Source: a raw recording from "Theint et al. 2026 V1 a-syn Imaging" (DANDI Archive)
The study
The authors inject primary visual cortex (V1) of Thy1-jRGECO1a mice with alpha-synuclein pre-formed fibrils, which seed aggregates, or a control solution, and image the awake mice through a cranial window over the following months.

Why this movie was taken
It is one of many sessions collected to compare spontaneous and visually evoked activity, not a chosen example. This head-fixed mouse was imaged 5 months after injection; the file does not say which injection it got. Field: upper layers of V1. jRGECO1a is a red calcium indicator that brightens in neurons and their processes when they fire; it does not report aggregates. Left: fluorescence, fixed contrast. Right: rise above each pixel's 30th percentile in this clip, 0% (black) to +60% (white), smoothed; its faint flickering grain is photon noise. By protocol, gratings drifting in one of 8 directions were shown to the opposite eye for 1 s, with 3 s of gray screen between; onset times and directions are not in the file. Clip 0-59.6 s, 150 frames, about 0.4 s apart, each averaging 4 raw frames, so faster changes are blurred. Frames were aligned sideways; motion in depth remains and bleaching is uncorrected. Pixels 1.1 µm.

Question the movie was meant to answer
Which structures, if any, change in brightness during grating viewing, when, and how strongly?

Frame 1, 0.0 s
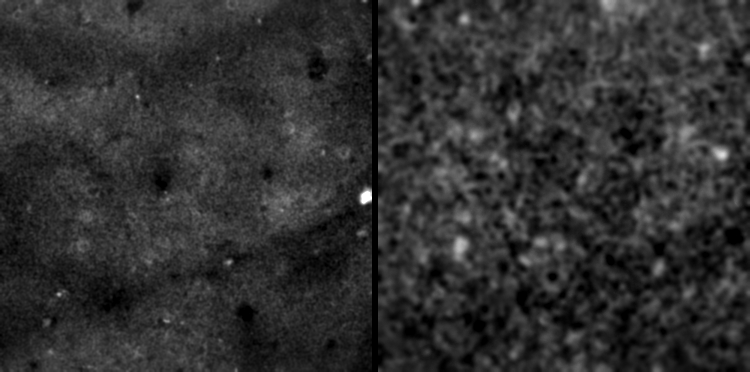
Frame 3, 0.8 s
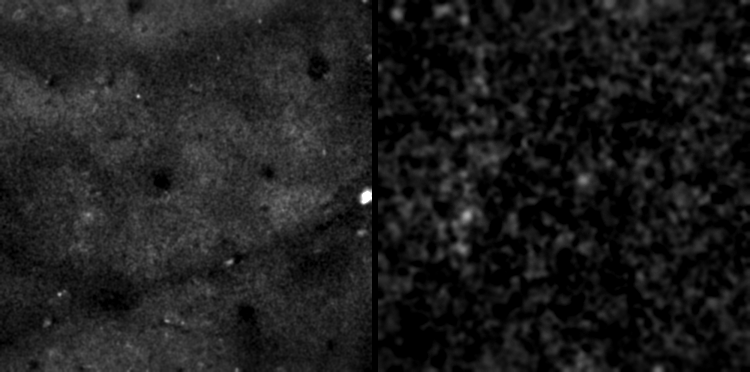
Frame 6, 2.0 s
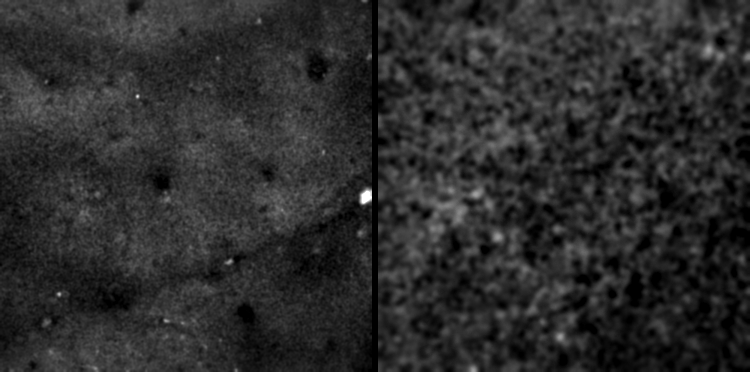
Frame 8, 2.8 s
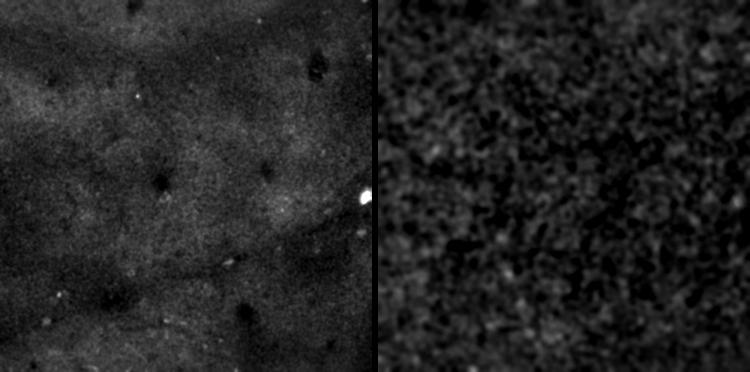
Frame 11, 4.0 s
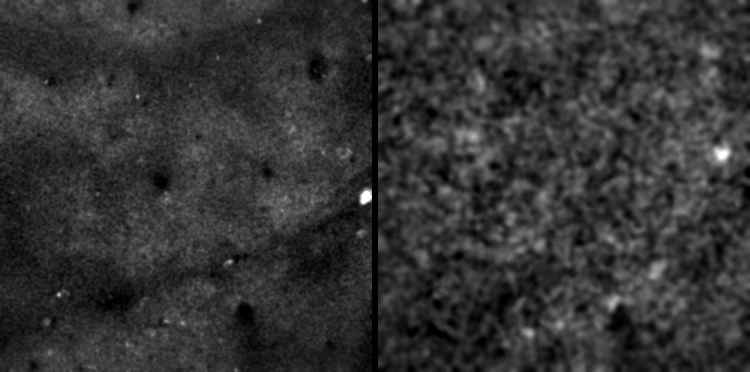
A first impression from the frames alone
One neuron follows a repeating 'two on, then weak or off' pattern across 4 s slots, as an orientation-tuned cell would under a fixed direction order. Seen: in the kymograph the neuron is raised near 0 and 4 s, weak at 8, absent at 12; strong at 16 and 20, weak at 24, absent at 28; raised at 32 and 36, absent at 40 and 44; raised at 48 and 52, weaker at 56, absent at 60. The neuropil rises in all these slots, and the earlier notes measured a correlation of 0.88 over eight pairs 32 s apart. Known: gratings had 8 directions and many V1 cells respond to both directions of one orientation. Inference: if direction advanced in equal 45° steps, four slots would be 180° and the cell would be orientation-tuned with a broad peak. The strongest slot within each pair varies (4 and 36 s, but 16 s), which could be direction bias or trial variability. If so, direction order and tuning can be recovered without the stimulus log. There are fewer than two full 32 s cycles, so chance is not excluded.

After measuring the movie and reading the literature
A V1 neuron tuned to repeating grating directions
One mouse visual-cortex neuron brightens in the same slots of an eight-step cycle over one minute of grating viewing, and part of the surrounding field (20 of 80 other active spots individually) repeats every eight steps too, as ordinary orientation tuning under a repeated stimulus list would give.

What could not be tested comes first: there is no stimulus log, the source paper is unavailable, and only 60 s of a 150 s session was supplied. The order of directions is therefore inferred, and the test for 45-degree steps did not single them out.

What is seen is secure for one cell. A ring-shaped soma brightens by about 0.2-0.45 of baseline in favoured 4 s slots and hardly at all in others. Its response predicts the response eight slots later (r=.87, 7 pairs, p=.005) and, less exactly, four slots later (r=.66, 11 pairs, p=.007). The third slot is silent at 8 and 40 s but present at 24 and 56 s, so 32 s is the better period and 16 s an approximate half-cycle.

One cell over fewer than two cycles could be chance, so I asked whether the rest of the field keeps the same clock. It does: with this cell excluded, patterns across 80 activity maxima are most alike eight trials apart (0 of 5,000 shuffles) and next most alike four apart (p=.0002). Individually, 20 of 80 maxima repeat strongly, where shuffles give 5 on average and 13 at most; 14 of 80 do not repeat. The repeat is present in 2 of 4 other grating movies, suggestive in the other 2, and absent in the spontaneous movie.

The four-trial similarity, which makes this look like orientation tuning, is strong only in this recording. It is inconsistent in 720, absent in 755 and 6283 and reversed in 825. Steps of 135 degrees and several irregular lists fit as well as or better than 45-degree steps. Orientation tuning is thus probable and a sequential order merely possible.

Could processing have made it? A 4 s trial is exactly ten displayed frames, so averaging cannot beat against the stimulus; frames are not duplicated, and sideways shifts do not follow the trace. Measurements used the fixed-contrast panel, not the rescaled one. The edge body and the whole field do correlate with the trace (.43, .59), but their slot amplitudes lack the two-on pattern. Motion in depth was not measured. The excerpt itself limits the inference to under two cycles.

Biologically this is ordinary: the nearest opened paper, PMC4846379, shows jRGECO1a-labelled V1 cells tuned to eight drifting directions. Nothing here bears on alpha-synuclein.

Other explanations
1) Chance under shuffled directions, about 3-5%. For: fewer than two cycles; 825 and 6283 not clearly periodic. Against: single-cell p=.005; 0 of 5,000 field shuffles in 721 and 755, 0 of 1,000 in 720. A pseudorandom list drawn once and reused is not chance and cannot be told from a fixed order here.
2) Fixed but non-sequential list with orientation partners at or near four trials, about 50%. For: better-scoring irregular orders; 755 prefers partners three trials apart and 825 is reversed at lag 4. Against: the graded lag profile in 721.
3) Neuropil or field brightness, under 3%. For: soma-field frame correlation .59, because both rise at each grating. Against: field slot amplitudes lack the pattern.
4) Motion, focus or edge-body spillover, under 3%. For: body correlation .43 and body lag-8 r=.53. Against: tiny uncorrelated sideways shifts, body lag-4 r=-.13. Depth motion was not measured.
5) Intrinsic two-on/two-off adaptation, about 2%. Against: slots 2 and 6 differ reproducibly, which needs 32 s memory; other maxima prefer other slots.
6) Alpha-synuclein effect: not testable; injection unknown.

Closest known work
Nearest: PMC4846379 (opened by keyword): jRGECO1a in mouse V1, eight directions 45 degrees apart, single-cell responses stable across trials and tuned to orientation. Same: indicator, area, stimulus class, effect. Differs: anesthetized, viral expression, known stimulus, 4 s gratings. Left as new: no biology; only that a repeat is detectable without a stimulus log.
PMC6181368 (opened by keyword): Thy1-jRGECO1a mice, V1 layer 2/3, eight directions, tuned cells. Differs: anesthetized, known stimulus.
PMC6448874 (opened by keyword): V1 tuning with eight directions in pseudo-randomized order unique to each experiment; a contrast case for the order inference.
PMC8643497 (opening of abstract only): cortical dysfunction after alpha-synuclein seeding; grating order not seen.
One search for recovering stimulus order from activity found no match, which is weak evidence of absence.

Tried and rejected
Ring-subtraction weights 0, 0.7, 1.0 and dropping the first slot: pattern unchanged. Ranking 2,520 orders: no unique order. Tracking the cell into 720: shift about 42 px, no certain match, weak trace. A shared list across 755, 825 and 6283: 755 and 6283 give the same best pairing, but 6283 has no secure repeat, so not pursued. Scanning all 10 phases and 40, 80, 150 maxima: strengthened 720, left 825 and 6283 undecided. My first wording that about 80 spots repeat was wrong: the set repeats as a pattern, 20 of 80 individually above r=.7.

